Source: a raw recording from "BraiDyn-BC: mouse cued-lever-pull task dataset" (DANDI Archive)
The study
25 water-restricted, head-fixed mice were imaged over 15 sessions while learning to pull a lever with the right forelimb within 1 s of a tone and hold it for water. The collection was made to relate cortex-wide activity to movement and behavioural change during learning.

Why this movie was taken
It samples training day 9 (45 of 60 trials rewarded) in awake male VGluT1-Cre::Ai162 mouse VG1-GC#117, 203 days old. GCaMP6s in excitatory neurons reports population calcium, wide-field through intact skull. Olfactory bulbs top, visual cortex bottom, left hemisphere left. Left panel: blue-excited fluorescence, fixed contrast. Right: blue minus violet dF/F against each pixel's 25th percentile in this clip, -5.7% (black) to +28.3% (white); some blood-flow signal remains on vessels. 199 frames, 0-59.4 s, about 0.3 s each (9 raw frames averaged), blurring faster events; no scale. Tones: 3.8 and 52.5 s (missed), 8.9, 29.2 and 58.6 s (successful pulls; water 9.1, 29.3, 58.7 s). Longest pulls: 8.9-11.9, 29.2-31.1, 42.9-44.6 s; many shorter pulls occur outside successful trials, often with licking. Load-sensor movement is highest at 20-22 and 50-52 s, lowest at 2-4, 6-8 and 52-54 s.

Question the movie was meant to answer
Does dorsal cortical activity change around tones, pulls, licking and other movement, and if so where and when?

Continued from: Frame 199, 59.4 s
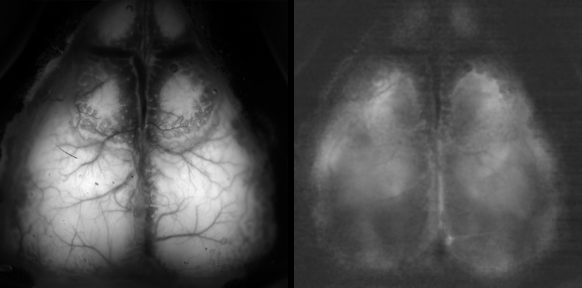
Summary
Excitatory neurons of dorsal cortex alternate between quiet and broad, mostly bilateral bursts every few seconds. GCaMP6s reports their pooled spiking and synaptic calcium. All 13 broad bursts begin within about 0.6 s of a lever pull with lick contacts, three of them cued and rewarded and ten not. Frontal motor and somatosensory cortex usually rise nearly together; frontal populations lead clearly only in some pulls (0.1, 42.9 s). Frontal cortex then usually fades first, limb/trunk somatosensory cortex outlasts it, and quiet returns with paired limb/trunk troughs. Motor drive followed by sensory feedback probably explains this order.

The first held pull gives a response building to 11.7 s; in the second, frontal activity halves by 30.9 s, before release. Heavy movement at 20-22 and 50-52 s, almost free of lever and lick contacts, sustains limb/trunk activity while frontal activity falls. Both missed tones (3.8, 52.5 s) fall near quiet and are followed by late pulls (5.1, 54.4 s) with bursts. Visual cortex and olfactory bulbs often follow different courses.

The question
Largely yes for action, no for tone. Frontal motor, limb/trunk and lateral somatosensory cortex rise on both sides with every pull of 0.5 s or more, rewarded or not, while much of visual cortex lags. Widespread bilateral activity before movement is known from other wide-field work (PMC8324299). A left frontal focus at 43.5 s (16% against 9%) best suggests crossed right forelimb drive, but the other pulls show little frontal asymmetry. Limb/trunk activity tracks body movement best (correlation with the load sensor 0.79, against 0.44 for frontal cortex).

Missed tones evoke no clear response: the small rise at 3.8 s starts before the sound, and at 52.5 s activity keeps falling. Successful tones, pulls, licks and water nearly coincide. Pulling and licking overlap in every burst here, so this clip cannot separate them; in a resting recording of the same mouse, pulls without lick contact also give bilateral frontal, lateral and limb/trunk activity, so licking is not required. Some bursts there occur without a recorded pull. Three rewarded trials, one unfinished, show no learning change.

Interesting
1. Limb/trunk troughs often follow activity in much the same places (24.3, 38.7 s). Withdrawn drive or local inhibition could cause them. Extra blood absorption is unlikely, because the violet reference, estimated from the two panels, rises by about 2-4% as these dips form, but imperfect subtraction could exaggerate them. The recurrence is fairly certain, the cause is not. Independent haemoglobin imaging and spike recordings there would decide.

2. Olfactory bulb signal usually brightens about 0.9 s after the frontal peak (12.6, 26.7, 56.1 s), with an exception at 9.3 s. It is as large before blood-flow correction (7-11%), and added blood would darken the bulbs, so blood flow is a weak explanation. Sniffing or arousal may alter mitral and tufted cell activity after movement. Confidence is moderate in the timing and low in the mechanism; recording respiration and pupil would test it.

3. Posterior visual foci can persist on one side while somatosensory cortex fades or is quiet (left at 13.5 and 24.3 s, right at 27.3 s). Eye movements, one-sided visual input or spontaneous activity could explain this. Confidence is moderate in the pattern and low in the cause; eye tracking and recordings in darkness would distinguish them.

